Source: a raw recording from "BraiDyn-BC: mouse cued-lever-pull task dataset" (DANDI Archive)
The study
An open dataset in which 25 head-fixed, water-restricted mice were imaged over 15 sessions while learning to pull a lever with the right forelimb within 1 s of a tone and hold it for water.

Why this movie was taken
It is one of many routine recordings, not chosen for what it shows. Awake male, VGluT1-Cre::Ai162, 193 days old, training day 14 of 15. GCaMP6s in excitatory neurons reports population calcium, filmed through the intact skull. Olfactory bulbs top, visual cortex bottom, left hemisphere left. Left panel: blue-excited fluorescence, fixed contrast, gamma 0.8. Right panel: blue minus violet dF/F against each pixel's 25th percentile in the clip, -4.4% (black) to +28.0% (white); some blood-flow signal remains on vessels. Excerpt 0 to 59.4 s, about 0.3 s per frame (9 raw frames averaged), so faster events blur. No spatial scale. Tones with successful pulls: 3.9, 10.3, 21.4, 28.3, 56.5 s; water about 0.5 s after each. Uncued pulls include 17.0, 34.6, 40.2 and 51.8 s; licks also at 17.3, 34.7 and 52.1 s. Load-sensor body movement was recorded.

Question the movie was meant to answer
How does activity across the dorsal cortex relate in time and place to tones, pulls, licking and body movement?

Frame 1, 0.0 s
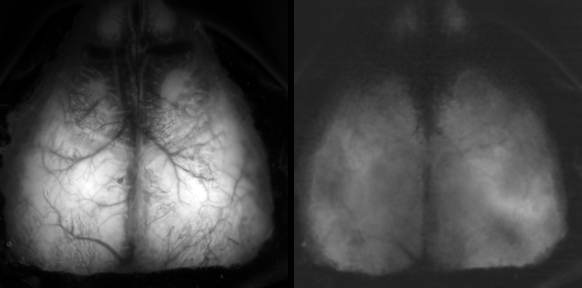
The dorsal cortex of an awake mouse is already moderately active before the first tone, at 3.9 s. Both hemispheres sit somewhat above their own quiet level (each pixel's 25th percentile), and the signal is uneven: a curved band in the right posterolateral cortex, probably at the border between posterior barrel and higher visual areas, stands out with no equally strong partner on the left. With no task event yet, whisking, posture or spontaneous activity could drive it; one frame cannot decide. The midline and the large veins stay dark, and some of that pattern may be blood.

The system is a sheet of excitatory, VGluT1-expressing neurons whose GCaMP6s fluorescence rises when spiking admits calcium. Each pixel pools many cells and their processes, weighted toward the upper layers, and the indicator outlasts the spikes by up to a second or so. Frontal motor areas lie behind the olfactory bulbs, then somatosensory cortex, with retrosplenial cortex along the midline and visual cortex at the back. These areas are linked by corticocortical, callosal and thalamic pathways.

In this trained mouse, the test is how a tone becomes a right-forelimb pull, commanded mainly by left motor cortex, then licking. Uncued pulls help separate movement from tone, though body movement may recruit much of the cortex.

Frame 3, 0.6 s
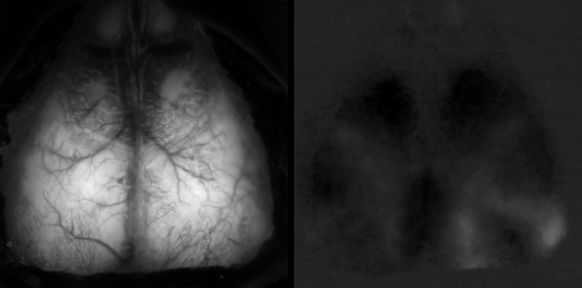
The cortex drops out of its widespread active state within about 0.6 s, well before the first tone, so this is a spontaneous or movement-linked swing in state. The fall is staggered: frontal motor cortex on both sides has already dimmed by 0.3 s, while posterior cortex and the olfactory bulbs keep signal longer. By 0.6 s frontal and retrosplenial cortex lie below their quiet level. Excitatory cells there have probably cut their firing together, perhaps as a movement ended, and calcium is clearing; such a steep drop may also include residual blood signal.

Right posterior cortex is the exception. A medial strip and a far-lateral patch stay raised around a darker centre, with no match on the left. This favours higher visual areas around a quieter primary visual cortex, so the earlier asymmetry looks like local activity outlasting the general decline, though its drive is unknown.

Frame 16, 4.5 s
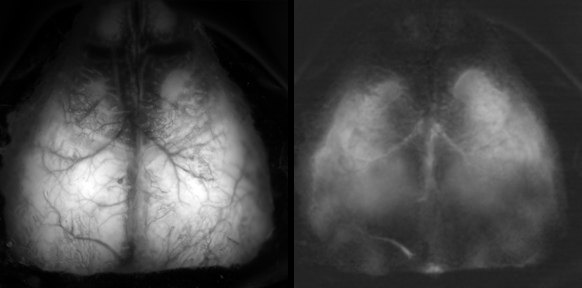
The task recruits frontal motor and somatosensory cortex together in both hemispheres: within 0.6 s of the 3.9 s tone, as the lever is pulled from 4.0 s and licks begin at 4.1 s, calcium rises steeply across both, reaches about 10% in medial somatosensory cortex, and stays weak toward the back. Licking and the rise precede the water at 4.4 s, so reward is not their trigger. Right frontal cortex reads higher than left, but the left is dimmer through the skull and also swings somewhat less in this mouse's task-free recording, so part of that bias is probably optical. The firmer reading is bilateral recruitment, not just a left motor command for the right forelimb. Recorded body movement, low before the tone, jumps in the bin starting at 4 s, so posture and orofacial movement probably contribute. Bright vessels and midline sinus are not neuronal and probably reflect residual blood signal.

Before the tone, the decline became nearly cortex-wide at 1.2 s, sparing the right far-lateral patch. Paired frontal and lateral somatosensory patches then rose at 2.4 s and faded by 3.3 s, perhaps with a small face or limb movement. Retrosplenial cortex was already faintly recovering at 3.3 s and clearer at 3.9 s, so the tone alone cannot explain its rise.

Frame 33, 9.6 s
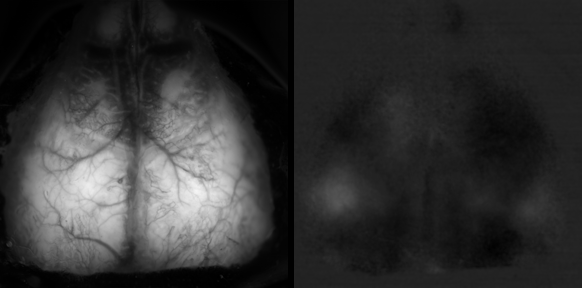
Activity shifts from frontal to limb somatosensory cortex while the lever is held, then collapses after release. The paired medial patches, probably hindlimb and trunk somatosensory cortex, have climbed since the pull and exceed frontal cortex by 5.4 s, and the olfactory bulbs have risen, perhaps with sniffing. At 6.3 s the frontal signal is fading while left somatosensory cortex, near the forelimb area, becomes the strongest site, about 26% against 20% on the right. The lever is held until 6.9 s, so this side suits feedback from, or control of, the working right forelimb. Visual and posterolateral cortex join by 7.2 s, just after release, with body movement still about twice the session average; a broader movement or arousal state fits better than slow indicator decay.

Signal falls steeply between 7.8 and 8.7 s, frontal cortex first, as body movement drops well below average. By 9.6 s most of the cortex sits at or below its quiet level. A left posterolateral patch, probably posterior barrel or neighbouring cortex, has newly emerged with a weaker right partner. It precedes the 10.3 s tone, so that tone cannot be its cause.

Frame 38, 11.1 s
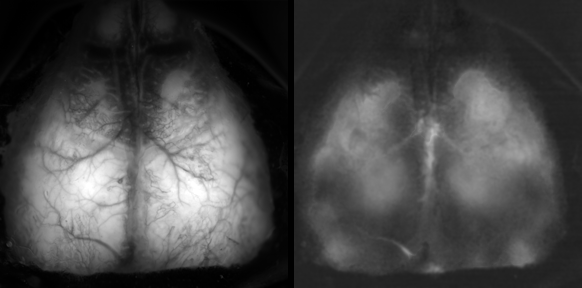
The second rewarded trial recruits the same bilateral network as the first, with similar timing. Between 10.2 and 10.5 s, around the 10.3 s tone and the pull from 10.4 s, calcium climbs abruptly in frontal motor and lateral somatosensory cortex. Paired medial patches, probably hindlimb and trunk somatosensory cortex, reach about 10% by 10.8 s, half a second after the tone, close to the 0.6 s they took in the first trial. Frontal cortex climbs less far, to about 12% against 17%, so pull vigour or posture may differ between trials. Licks begin at 10.4 s, before the water at 10.8 s, so orofacial movement overlaps the onset.

The cortex was already shifting before the tone. At 9.9 s the left posterolateral patch strengthened and a left frontal patch appeared, with a right frontal partner by 10.2 s, perhaps reflecting whisking or movement preparation. That posterolateral site becomes a relative trough by 10.8 s while its neighbours rise, so its activity did not simply spread. Visual cortex lags, brightening mainly at its lateral edges. The sudden sinus and vein signal is probably blood, not spiking.

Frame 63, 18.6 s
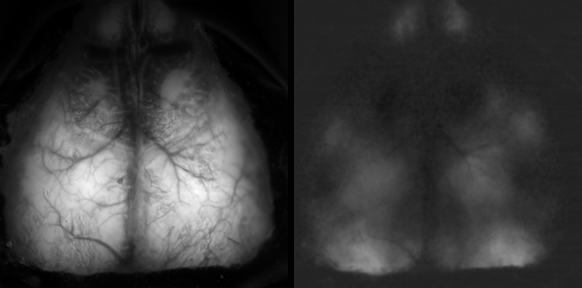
An uncued pull engages more of the cortex than the rewarded pull before it, in a different balance, so neither tone nor water is needed. The cortex had fallen almost everywhere to or below its quiet level by 16.2 s, except a right visual focus present since 15.3 s. Retrosplenial and midline cortex brighten at 16.8 s, just before the 17.0 to 17.4 s pull. The whole-cortex average then peaks at about 10% at 17.7 s, above the 8% after the 10.3 s tone, although frontal cortex reaches only about 7%. Visual cortex surges at 17.7 s and dominates by 18.6 s, when frontal cortex is quiet. Visual drive, arousal or a rebound could explain that late activity.

After the rewarded pull, activity lasted through the hold, which ended at 13.1 s, and then revived in somatosensory cortex at 13.5 s as the lever was pulled again. Frontal cortex collapsed by 15.0 s while the olfactory bulbs stayed active. Visual cortex remained low at 13.5 s, so its late recruitment in the first trial is not a fixed stage. The midline sinus and its veins flashed at 17.1 s and faded by 17.4 s while cortex kept rising, which separates that signal, probably blood, from cortical activity.

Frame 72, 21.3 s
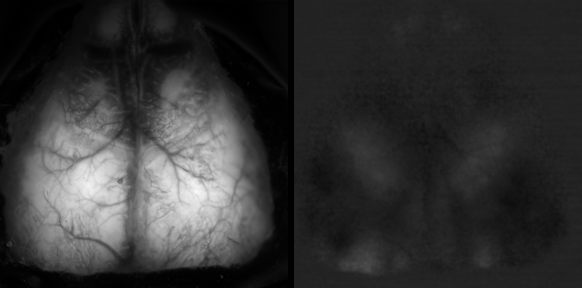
The cortex drops out of the active state that followed the uncued pull and stays near its quiet level until just before the 21.4 s tone. The fall is steep: by 19.2 s frontal and lateral cortex lie below quiet level, while weak medial patches, probably hindlimb and trunk somatosensory cortex, persist. Right visual cortex outlasts the left, still visible at 19.5 s, so their paired activity ended unequally. The olfactory bulbs fade by 19.8 s, perhaps as sniffing eased.

At 19.8 s a left posterolateral patch, probably higher visual cortex, appears abruptly without an equal right partner and is gone by 20.4 s. It lies well behind the probable posterior barrel site that rose before the 10.3 s tone, so these are different local events, and no broad frontal rise follows this one. A local sensory input or spontaneous burst could explain it; body movement is very low at 18 to 20 s. Left visual cortex then brightens at 21.0 s and is fading at 21.3 s, when oblique, paired somatosensory bands remain weakly active. Frontal cortex shows no clear build-up before the tone.

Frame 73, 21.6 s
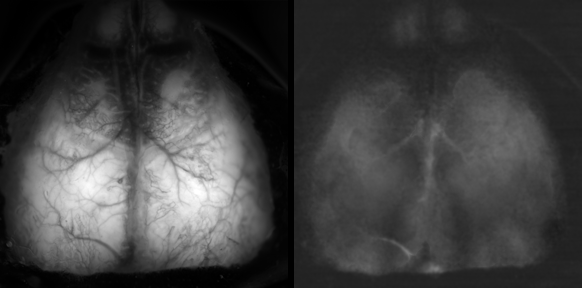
The third tone switches on the bilateral frontal motor and somatosensory network from a near-quiet state. Calcium rises across these areas within one 0.3 s step around the 21.4 s tone and the pull from 21.5 s. With no frontal build-up beforehand, this onset looks more tightly tied to the tone or the movement it triggers than the 10.3 s trial did. It starts before water at 21.9 s, so reward is an unlikely trigger, but licks begin at 21.6 s, and hearing the tone, starting the pull and the first licks cannot be separated here.

Both hemispheres rise, with the right frontal and lateral areas modestly ahead, which favours whole-body or orofacial engagement over a left forelimb command alone. The rise is broad: lateral somatosensory cortex leads by amount, while probable hindlimb and trunk cortex gains about as much as frontal cortex in the same step, and visual cortex only slightly less on the left. The olfactory bulbs rise too, perhaps with a sniff.

The sinus and its tributary veins brighten as in the earlier rewarded trials, probably from blood; the faint edge outside the cortex follows the cortical average and is probably scattered cortical light.

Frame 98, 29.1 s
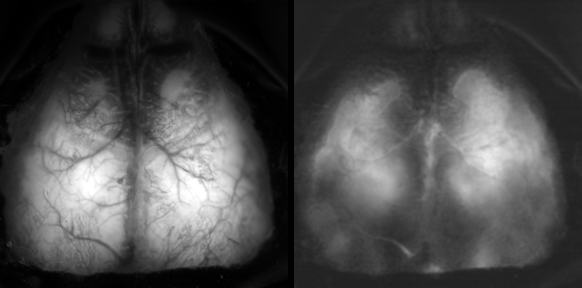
The fourth rewarded trial drives the bilateral frontal and somatosensory network from a quiet but asymmetric state. Right frontal and somatosensory cortex lay below quiet level at 27.9 s, yet by 29.1 s, 0.8 s after the tone, the right side is the most active. Right posterolateral and visual sites were among the first to rise, at 28.5 s. Paired medial patches, probably hindlimb and trunk somatosensory cortex, have already joined. The strong right side again argues against a left command alone for the right forelimb; posture or licking, which began at 28.5 s, probably contributes.

During the third trial's hold, which ended at 24.3 s, activity moved backward: medial somatosensory patches were strong by 22.8 s, with the left focus strongest, and frontal cortex was fading by 25.2 s, when a right posterolateral focus, probably posterior barrel or higher visual cortex, stood out. The olfactory bulbs peaked around 24.0 to 25.2 s but are weak at 29.1 s, so they seem to follow a later phase, perhaps sniffing or drinking. After the collapse by 26.7 s, a left somatosensory patch persisted to 27.9 s, too steady for calcium decay alone. Body movement was near zero from 26 to 28 s, so this probably reflects continued local firing, perhaps from steady limb contact.

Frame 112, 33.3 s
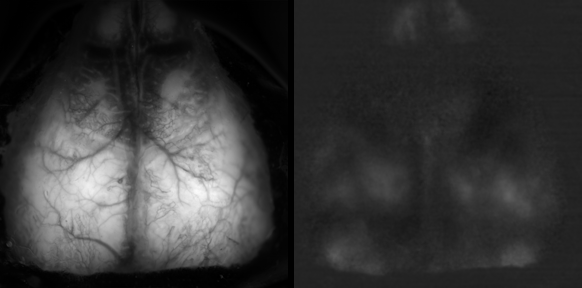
The rewarded response shifts from a right-biased frontal and lateral somatosensory state to a left-biased medial one while the lever is held, then shuts down. By 30.6 s, right frontal cortex has weakened and left medial somatosensory cortex, probably limb and trunk, is strongest; it holds until 31.8 s. That plateau, about 3 s after water, needs continued firing rather than calcium decay, and the lever is held until 31.5 s. A left focus at much the same site also led the right late in each of the three earlier rewarded holds, here about 21% against 14%. It lies opposite the working right forelimb, so feedback from, or control of, the holding limb is plausible, though asymmetric posture could do the same.

The olfactory bulbs rise by 29.7 s, roughly a second after water and earlier than their third-trial peak, and outlast frontal cortex, consistent with sniffing during drinking.

Activity collapses between 31.8 and 32.7 s, and the sinus signal goes with it, just after lever release and as body movement falls from about three times the session average to a third of it. A right posterolateral focus stands out at 32.7 s, as late in the third trial, and persists at 33.3 s with weak medial somatosensory and paired posterolateral visual patches. Frontal cortex is then quiet, on the right slightly below its quiet level, with no build-up 1.3 s before the next uncued pull.

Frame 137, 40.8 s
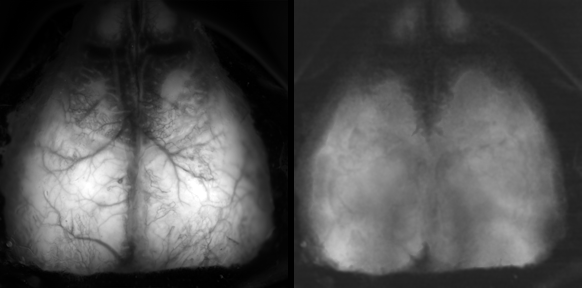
Uncued pulls engage different amounts of cortex, so pulling the lever does not set a fixed activity pattern. Visual cortex lies below its quiet level at 34.5 s, just before the pull held from 34.6 to 35.6 s, which is accompanied by licks. At 35.7 s both hemispheres are active in frontal and lateral somatosensory cortex, strongest in paired medial patches, probably hindlimb and trunk, while retrosplenial and visual cortex stay low. This suggests posture as well as forelimb movement. By 37.2 s only the medial patches remain clear, with the olfactory bulbs brighter, perhaps from sniffing. A brief pull at 37.3 to 37.5 s is followed by only a weak bilateral rise at 37.8 s, about 2% averaged over the cortex.

After quiet at 38.4 s, left posterior patches flicker, and weak frontal and medial visual activity is present at 39.6 s, 0.6 s before the 40.2 s pull, perhaps preparation or other movement. By 40.8 s, as that pull ends, nearly the whole cortex is active, including retrosplenial cortex, with posterolateral visual areas strongest. Body movement is only slightly above average in that bin, so broad arousal is as likely a drive as whole-body movement. No tone, and no listed lick, accompanies this pull, so neither appears necessary for cortex-wide activation.

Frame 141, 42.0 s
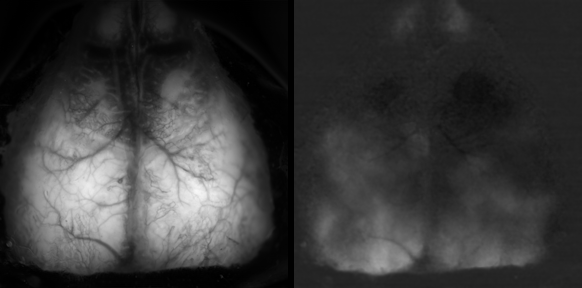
The cortex-wide state after the uncued pull peaks in visual areas, then collapses from front to back. At 41.1 s, 0.9 s after pull onset and 0.3 s after release, both posterolateral visual regions reach their strongest signal, about 25%, while frontal cortex has stopped rising near 8%. Frontal motor cortex falls through 41.4 s and lies below its quiet level by 42.0 s, more deeply on the right, while weak left lateral somatosensory and bilateral visual activity remains. Signal halves in about 0.4 s in frontal and 0.7 s in visual cortex. GCaMP6s in other mice halves in about 0.4 to 0.65 s (PMC4177405), so an abrupt end of shared firing can explain most of the fall.

Visual cortex does not simply decay in place: the left posterolateral site that was strongest at 41.1 s becomes a trough by 42.0 s, between a lateral strip and a more medial visual patch. Different visual areas are therefore switching off at different rates, perhaps with changing visual input or lingering arousal. The olfactory bulbs also outlast frontal cortex, without water, so drinking is not required.

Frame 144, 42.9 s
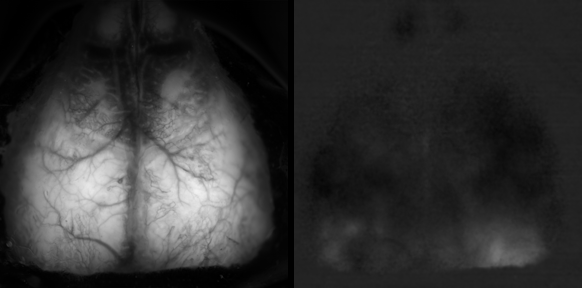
The cortex completes its shutdown after the uncued pull, then visual cortex switches on separately, mainly in the right hemisphere. Left somatosensory and bilateral visual activity fade through 42.3 s, and by 42.6 s frontal and lateral cortex lie below their quiet level, deepest on the right. The olfactory bulbs lose most of their signal within one 0.3 s step and fall below quiet level by 42.9 s, perhaps as sniffing eased.

Right posterolateral visual cortex then brightens between 42.6 and 42.9 s. Because this follows near-quiet, it reflects new firing rather than lingering calcium. A weaker left patch rises at a roughly matching site, while more medial left visual cortex, active at 42.0 s, is now a trough. Unequal visual input, an eye movement or a spontaneous burst could drive this. Frontal and somatosensory cortex are still quiet, but a lever pull is logged at 43.1 s, at or just after this frame, so the visual rise could also belong to the lead-in to that movement.

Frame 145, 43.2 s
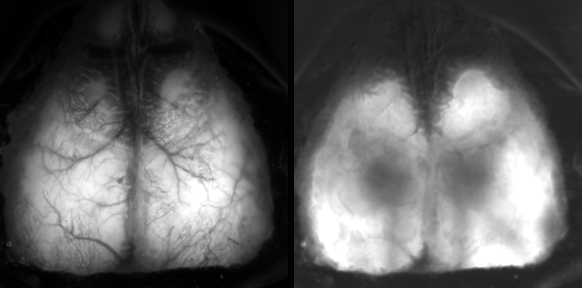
Nearly the whole dorsal cortex switches on within one 0.3 s step as the mouse pulls the lever again at 43.1 to 43.4 s, with no tone or lick listed. The whole-cortex average goes from about zero to 19%, the largest so far. Frontal motor, lateral somatosensory and visual areas rise together on both sides, and right lateral somatosensory cortex, probably including barrel cortex, and both visual regions reach the top of the display range, so their true peaks are higher. A rise this fast and widespread suggests a shared drive rather than slow spread from one area. Body movement in this 2 s bin is below the session average, which argues against a large, sustained movement; a brief twitch or startle, whisking or arousal fits better. In other mice, brief fidgets engage up to 47% of excitatory visual neurons (PMC9512619), so such a drive can reach visual cortex.

The recruitment is not uniform. Paired medial patches, probably hindlimb and trunk somatosensory cortex, are relative troughs here, although they were strongest after the 34.6 s pull. The olfactory bulbs only return to about their quiet level, so any sniffing response has yet to appear. The right visual rise at 42.9 s may have been this event's leading edge.

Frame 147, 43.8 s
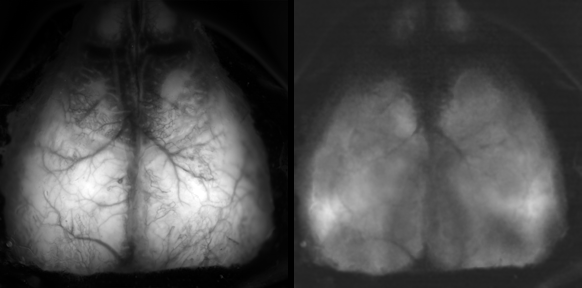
The cortex-wide burst is brief: within 0.6 s, by which time the lever is free again, most areas lose about half their signal or more, leaving the cortex moderately active. Frontal and visual cortex fall steeply by 43.5 s, halving in about half a second, while right lateral somatosensory cortex holds longer. That is close to the clearance of GCaMP6s measured in other mice (PMC4177405), so the drive probably stopped almost as suddenly as it began.

Paired medial patches, probably hindlimb and trunk somatosensory cortex, do the opposite: they hold or rise as their neighbours fall, so the troughs fill in. Delayed limb or trunk input after the pull, or after an initial startle-like movement or whisking, could explain this. The olfactory bulbs also rise late, by 43.8 s, perhaps with a sniff.

What remains strongest is a pair of posterolateral foci, probably posterior barrel or neighbouring higher visual cortex, with a trough behind the right one. A left medial frontal patch, probably secondary motor cortex, also persists without an equal right partner.

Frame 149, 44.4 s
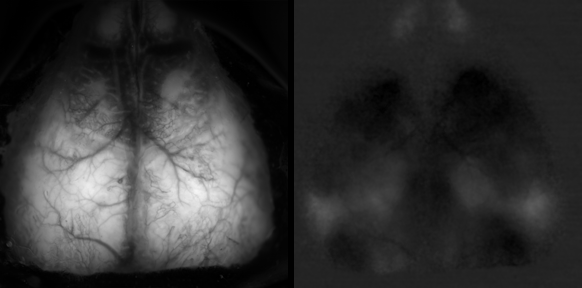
The moderate activity left by the cortex-wide burst does not last: frontal motor cortex on both sides falls below its quiet level by 44.4 s, roughly 1.2 s after the burst and 1 s after the lever was released. The left medial frontal patch lasts to 44.1 s, with a faint right partner, and is then lost. The decline from the peak is continuous and near the indicator's own clearance, so firing has probably dropped across the cortex. Lying below the quiet level needs no extra cause, since that reference is only the lower quartile of the excerpt.

What survives is a paired posterior pattern: both posterolateral foci, probably posterior barrel or neighbouring higher visual cortex, and weaker medial patches, probably hindlimb and trunk or posterior parietal cortex. They are fading too, so lingering calcium or tapering whisker and body input could explain them. Paired visual areas behind them lie below quiet level, so visual drive seems a less likely cause. The olfactory bulbs again outlast frontal cortex.

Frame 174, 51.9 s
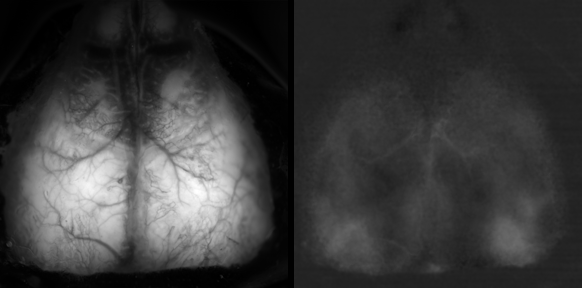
With body movement mostly far below average, the cortex cycles through local, often right-sided states around two brief uncued pulls, then returns to weak bilateral activity at the 51.8 s pull. The shutdown is nearly complete by 45.6 s, sparing a right lateral somatosensory patch, probably barrel cortex. Right visual cortex rises at 45.9 s, and the 46.2 s pull comes with weak bilateral activity, stronger on the right. Visual cortex is active on both sides at 46.8 s. By 48.0 s only a strong right visual focus stands out; frontal and retrosplenial cortex join at 48.3 s. The 48.9 to 49.1 s pull is then followed at 49.2 s by a bilateral peak, strongest in left posterior barrel or neighbouring cortex. Right visual cortex thus leads both pulls, perhaps with an eye movement, visual input or preparation.

At 50.4 to 50.7 s activity is again mainly right-sided, with paired retrosplenial cortex joining, while probable hindlimb and trunk areas are troughs. No pull is listed then, so such states also occur alone; asymmetric whisking is plausible.

At 51.9 s frontal cortex is only modestly active and visual areas lead, so this pull's onset also lacks a left motor bias. The olfactory bulbs are below quiet level; the bright sinus and veins probably carry blood signal.

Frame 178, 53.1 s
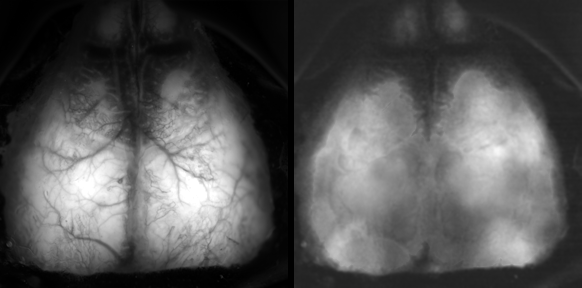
The uncued pull builds into a strong bilateral response in two stages that match two lever movements, one held from 51.8 to 52.7 s and another at 53.1 s. By 52.2 s, just after licks begin at 52.1 s, right posterolateral visual cortex has surged to about 20%, with a smaller left partner, while frontal motor and somatosensory cortex climb. Visual activity then fades through 52.8 s as frontal and lateral somatosensory cortex and paired medial patches, probably hindlimb and trunk, strengthen. Visual cortex thus leads without staying locked to the movement-linked network.

At 53.1 s, as the second pull is logged, visual cortex rebounds, retrosplenial cortex rises and the olfactory bulbs switch on. Body movement averages twice the session mean in this bin, so a renewed movement with arousal, perhaps with a sniff, would explain this surge. No tone or water is listed, so pulling, licking and posture are likelier drives than reward. Right somatosensory cortex is strongest, again without a left motor bias. The sinus jumps too, so blood signal probably adds a little near the vessels.

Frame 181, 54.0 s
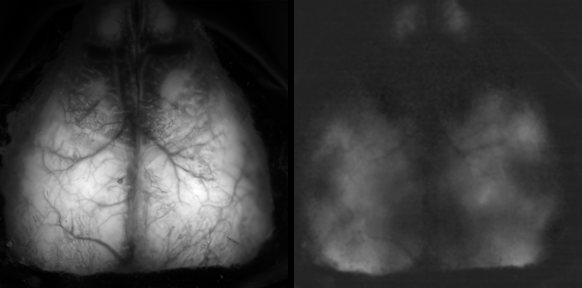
The surge with the second lever movement lasts less than a second, and the cortex again shuts down from front to back. Frontal motor cortex dims by 53.4 s, while right posterolateral visual cortex and the olfactory bulbs rise slightly, so the areas do not turn off on one shared clock. All then fall, and by 54.0 s frontal cortex is close to its quiet level, 0.9 s after the 53.1 s pull. Frontal signal halves in about 0.55 s and the cortex-wide average in about 0.8 s, compatible with GCaMP6s clearing (PMC4177405) once movement or arousal drive is withdrawn.

Somatosensory cortex breaks into pieces as it fades: a right anterolateral patch, perhaps face or forelimb cortex, and a small right medial focus, probably trunk or posterior parietal, survive. Paired lateral sites, possibly barrel or neighbouring secondary somatosensory cortex, become troughs, which would fit whisker input ending before other body input. The posterior margin of visual cortex is still among the strongest sites, and the bulbs remain weakly active.

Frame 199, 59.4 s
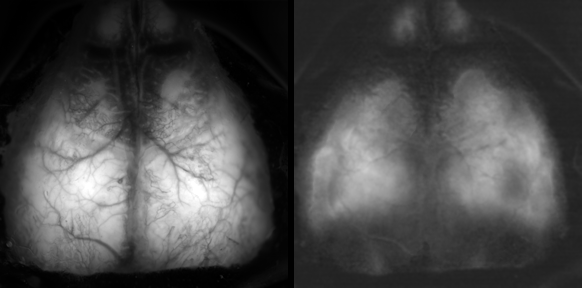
The fifth rewarded trial repeats the sequence of the fourth: the cortex goes from deep quiet to bilateral frontal activity, then to left-biased medial somatosensory activity while the lever is held. By 55.8 s nearly all of it, olfactory bulbs included, is at or below its quiet level. Two discrete posterolateral visual foci appear at 56.4 s, about when the 56.5 s tone sounds, with right frontal cortex still weak. At 56.7 s frontal cortex is rising, more on the right. Those foci no longer stand out by 57.6 s, so early visual recruitment is not confined to uncued pulls; a brief arousal or eye movement could drive it.

By 57.6 s frontal and lateral somatosensory cortex are strong, joined by paired medial patches, probably hindlimb and trunk. The left patch dominates at 58.5 s, about 25% against 20%, as frontal cortex weakens. A left focus at this site has led late in every rewarded hold, opposite the working right forelimb, which suggests limb feedback or control, or asymmetric posture. The bulbs return after water, consistent with sniffing while drinking.

At 59.4 s, just after the lever is released at 59.3 s, activity is more even between hemispheres, with visual cortex low. Body movement is the highest of the excerpt, and the sinus has dimmed while cortex stays active, so this sustained state is probably largely neuronal and movement-linked.

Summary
Excitatory neurons of the dorsal cortex switch between quiet and widely active states, probably through shared movement and arousal drive plus corticocortical, callosal and thalamic links. After the tones at 3.9, 10.3, 21.4, 28.3 and 56.5 s, calcium rose within about 0.6 s in frontal motor and somatosensory cortex of both hemispheres. Activity then moved from frontal to medial somatosensory cortex, probably limb and trunk, while the lever was held for about 3 s; in the four trials followed to the end it collapsed soon after release. At 59.4 s, at release, somatosensory cortex is still strongly active while visual cortex is low.

Uncued pulls engaged overlapping but variable areas: at 40.8 s nearly the whole cortex was active, and at 18.6 s, after the 17.0 s pull, paired visual areas dominated as frontal cortex fell quiet. The largest burst, at 43.2 s, came with a brief pull and no tone or lick; by 43.8 s mainly posterolateral foci stood out. Shutdown usually began frontally, and the two fastest collapses, after 41.1 and 43.2 s, were near the indicator's own clearance. Sinus and vein signals are probably blood.

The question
The movie answers this partly. Tones with pulls reliably precede bilateral frontal and somatosensory activation, most cleanly at 21.6 s, which began from near-quiet, and again at 29.1 and 57.6 s. Uncued pulls at 35.7, 40.8, 43.2 and 53.1 s show that neither tone nor water is required, and 40.8 and 43.2 s that licking is not. Their variety shows that a pull sets no fixed pattern. Recorded body movement tracks the cortex-wide average closely (r = 0.88 over 2 s bins), less so visual cortex (about 0.45). The 43.2 s burst came in a bin of below-average movement, so load alone does not set its size. Onset shows no left motor bias for the right forelimb; part of the right frontal excess is probably optical. Late in each hold, though, left limb somatosensory cortex leads. Tone, pull and licking fall too close together to separate at 0.3 s per frame, with only five rewarded trials.

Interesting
1. Left limb somatosensory cortex exceeds its right counterpart late in all five rewarded holds (17 to 22% against 13 to 17%), opposite the working forelimb; this mouse's task-free recording lacks a clear left bias there, and another trained mouse also shows a stronger left side in some holds. The bias is clear, its cause less so: limb feedback, control or asymmetric posture. Test: limb tracking, aligning to lever release, and changing the pulling limb.

2. Visual cortex is partly uncoupled from the movement-linked network: low at 59.4 s, dominant at 18.6 s, and mainly right-sided at 48.0 s, before a pull. Eye movement, visual input or spontaneous firing could drive it. I am fairly sure of the uncoupling, unsure of the source. Test: pupil and eye tracking, with recordings in darkness.

3. The olfactory bulbs often outlast frontal cortex, as at 18.6 s and 42.0 s, both after unrewarded pulls. Sniffing might explain this; confidence is moderate for the timing and low for the cause, since blood may contribute. Test: record respiration, with GFP or violet-channel controls.

